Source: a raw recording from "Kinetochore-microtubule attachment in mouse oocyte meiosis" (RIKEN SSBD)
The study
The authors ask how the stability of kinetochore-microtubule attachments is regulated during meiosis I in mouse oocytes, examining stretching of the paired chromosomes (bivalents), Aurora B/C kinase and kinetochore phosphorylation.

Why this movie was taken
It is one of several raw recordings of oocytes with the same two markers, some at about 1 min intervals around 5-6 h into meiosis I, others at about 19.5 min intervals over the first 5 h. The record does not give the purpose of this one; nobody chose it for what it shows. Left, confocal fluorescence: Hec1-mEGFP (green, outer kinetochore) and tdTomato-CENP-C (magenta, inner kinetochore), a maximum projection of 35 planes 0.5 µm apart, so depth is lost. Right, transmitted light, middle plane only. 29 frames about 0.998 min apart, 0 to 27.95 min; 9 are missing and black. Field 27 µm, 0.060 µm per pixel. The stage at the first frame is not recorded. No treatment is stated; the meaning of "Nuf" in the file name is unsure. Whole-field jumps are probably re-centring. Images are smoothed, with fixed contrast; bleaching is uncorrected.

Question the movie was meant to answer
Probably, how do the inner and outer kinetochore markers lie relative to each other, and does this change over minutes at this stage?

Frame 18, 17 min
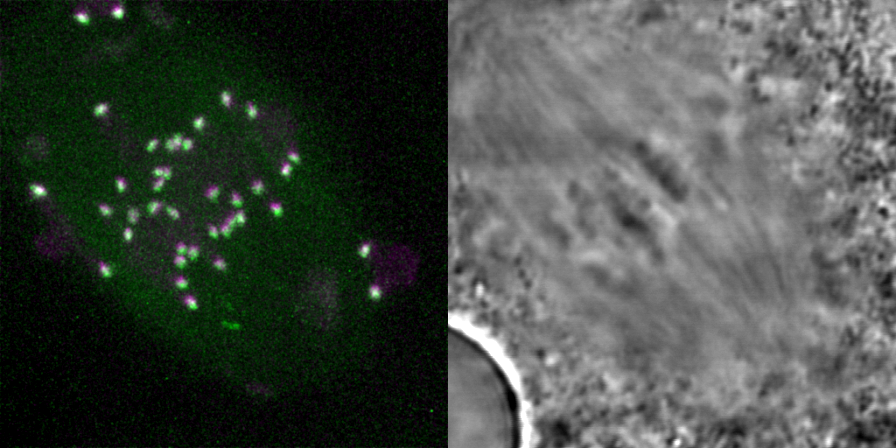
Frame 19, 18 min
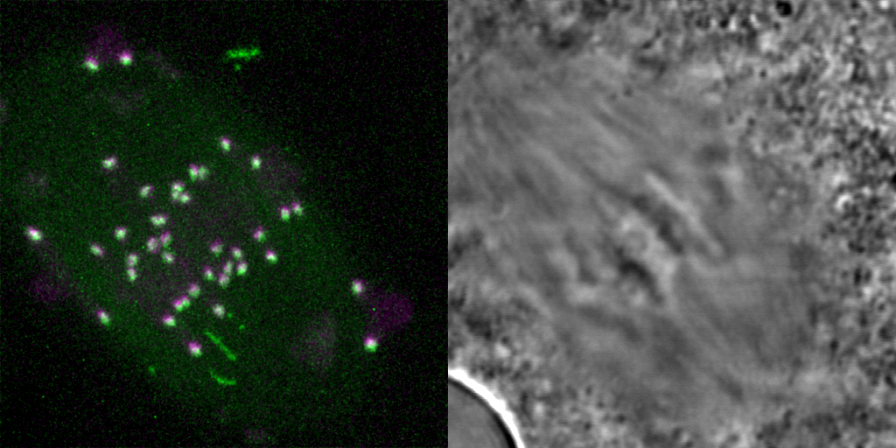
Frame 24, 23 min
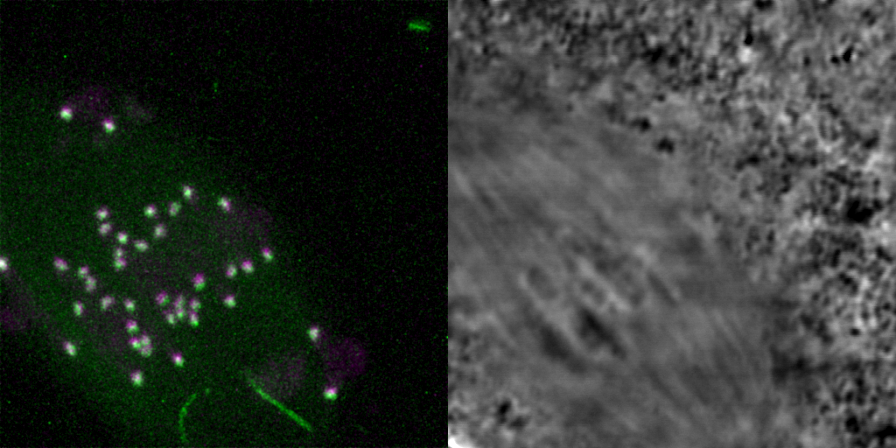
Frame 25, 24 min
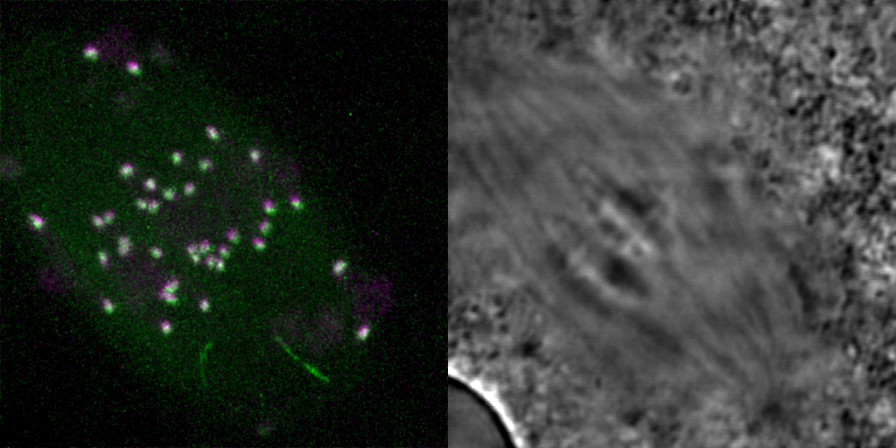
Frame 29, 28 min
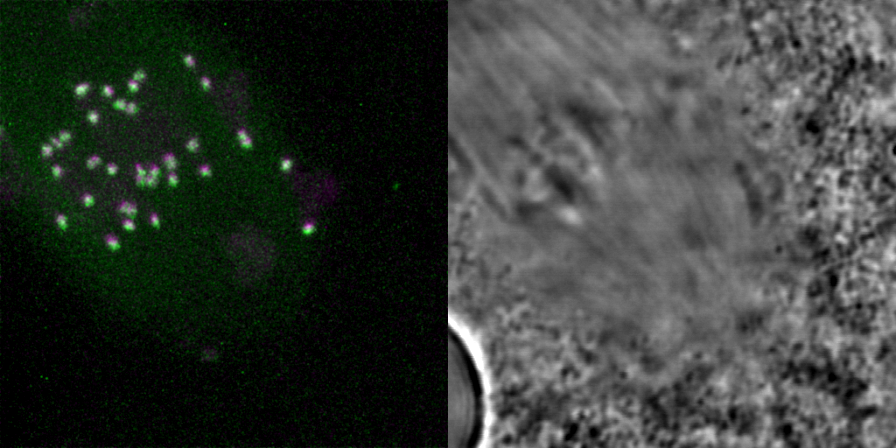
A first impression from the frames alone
Two thin Hec1-only threads keep their places for a minute, so they look like filaments rather than particle tracks. The frames show two slender threads in the Hec1 channel, one nearly straight (about 5 µm by eye at 23 min) and one curved, with no CENP-C. One minute later both are still there. Judged against the end pair and the long bivalent, they lie in nearly the same places with similar orientations, though shorter. Both are gone by 26 min. A drifting particle smeared during the depth scan should move on and draw a different track in the next stack, so persistence favours real linear structures. Inference: they may be tagged-Hec1 polymers, or stray microtubule bundles decorated by excess Hec1, which is known to bind microtubules. Their shortening could be disassembly or movement out of the imaged depth. The notes left filament versus drifting particle open.

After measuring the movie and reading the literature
Hec1 threads in mouse oocytes look like real filaments
In six of six movies of mouse egg cells, an injected, glowing kinetochore protein (Hec1) also marks thin fibres away from the chromosomes; they are most plentiful at the start of meiosis, but whether they are made of Hec1, are Hec1-coated microtubules, or occur in uninjected eggs is untested.

Hec1 belongs to the outer kinetochore, which holds microtubules. A tagged copy should mark dots on chromosomes and a spindle haze. What cannot be tested comes first: there are no single planes, tubulin label, drug treatment or uninjected oocytes here, so the composition and cause of the threads stay open.

What is seen: 2 of 2 named threads are present at 23 and 24 min and absent at 26 min. The straight one is about 5 µm long, nearly continuous and without CENP-C. Aligned on 37 kinetochores, both recur beside their earlier positions, shifted together by roughly a micrometre. One other rod is followed for nine minutes, though its identity is inferred, it rotates by tens of degrees and its length does not fall steadily. The reader's inference of real linear structures is well supported.

They are not rare. All 6 of 6 movies have Hec1 filaments, and 3 of 3 early movies open with a dense web while nuclei are visible. In those three, filament length in the field falls from 154-262 µm to zero by about 230-290 min, not smoothly in L12 (46 then 62 µm). Yet 3 of 3 movies at 5-6 h still have filaments, with no clear decline in L8 and new ones appearing in the main movie. Calling the late threads remnants of the web is therefore an inference; they may drift in from outside the field.

Could processing create this? A maximum projection can line up separate dots and crowd a web by stacking depths, and it hides tilt, so lengths are projected. It does not readily make the same two curves twice. Missing frames, per-movie contrast, uncorrected bleaching and different depth ranges (about 25 versus 17 µm) weaken comparison between movies. Bleaching alone is unlikely to erase filaments while kinetochores remain visible.

Their nature is unsettled. Hec1-rich polymers or bundles (about 50%) fit rods lying off the spindle and brighter than its haze, but those pixels were selected for brightness and the ratio is only 1.6-1.7 in L13. Microtubules coated by excess Hec1 (about 41%) fit L13's streaks along the spindle.

The source paper was not available; its abstract does not mention filaments. The nearest known result that I opened is worm 'linear elements' of outer kinetochore proteins, with similar structures cited in fly and cow oocytes. Only the mouse case with injected protein is left as new. Staining endogenous Hec1 and tubulin in uninjected oocytes would decide whether it is natural.

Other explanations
1) Cytoplasmic microtubules or bundles coated by excess Hec1, perhaps released as Hec1 is phosphorylated: about 41%. For: Hec1/Nuf2 binds the microtubule lattice in vitro (stated in PMC3030568); L13 streaks follow the spindle axis. Against: isolated rods away from the spindle, brighter than haze, with the bias stated above. Not excluded. 2) Another fibre system or membrane coated by Hec1: about 5%; no test. 3) Particle smeared in the depth scan, or separate dots in depth projected into a line: about 3%; does not readily explain recurring curved shapes or the web, but the single-plane test could not be run. 4) Camera, compression or colour bleed-through: under 1%; absent from red in the main movie, moves with the sample.

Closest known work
Nearest: PMC13245919 (opened, passages): outer kinetochore proteins form cytoplasmic 'linear elements' in C. elegans oocytes, starting as puncta just before nuclear envelope breakdown, about 2.2 µm long, interacting with microtubules, needing HIM-10 (Nuf2) to elongate, gone in anaphase I. It cites similar structures in Drosophila and bovine oocytes (Wu et al. 2023, not opened). Same: oocyte, outer kinetochore protein, transient filaments. Different: mouse, injected tagged Hec1, often longer threads. Left as new: only that the tagged protein does this in mouse oocytes. PMC2761730 (opened, passages): Mps1 and Polo ooplasmic filaments in Drosophila oocytes; different proteins, hypoxia-dependent. PMC3659288 (opened, passages): before nuclear breakdown most Hec1 in mouse oocytes lies outside the nucleus; no filaments described in passages read. PMC7253481 (opened, passages): injects Ndc80-sfGFP with Nuf2 in mouse oocytes; no filaments in passages read. PMC12056248 (opened, passages): Hec1-GFP in mouse oocytes; none in passages read. PMC3030568 (opened, passages): EGFP-Hec1 in human cells; none in passages read. PMC6224608 (abstract only): RZZ filaments; a different complex.

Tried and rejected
Rejected: colour bleed-through in the main movie; confinement to the pole region. Not accepted: disassembly of the two named threads (one is cut by the edge, depth unknown). Withdrawn from my first version: 'two to four times brighter than haze' (correct range 1.6-4.1, on threshold-selected pixels) and a drift of 1.6 µm (correct about 1.8). The near-zero CENP-C values of a check are circular, since red-bright pixels were masked first; in early movies absence from red rests on the pictures only. Uninformative: filament density inside versus outside the haze, because the web raises the mask. Against transfer to a soluble pool: haze did not rise as filaments fell. Not testable: exclusion from the nucleus, in a 25 µm deep projection.

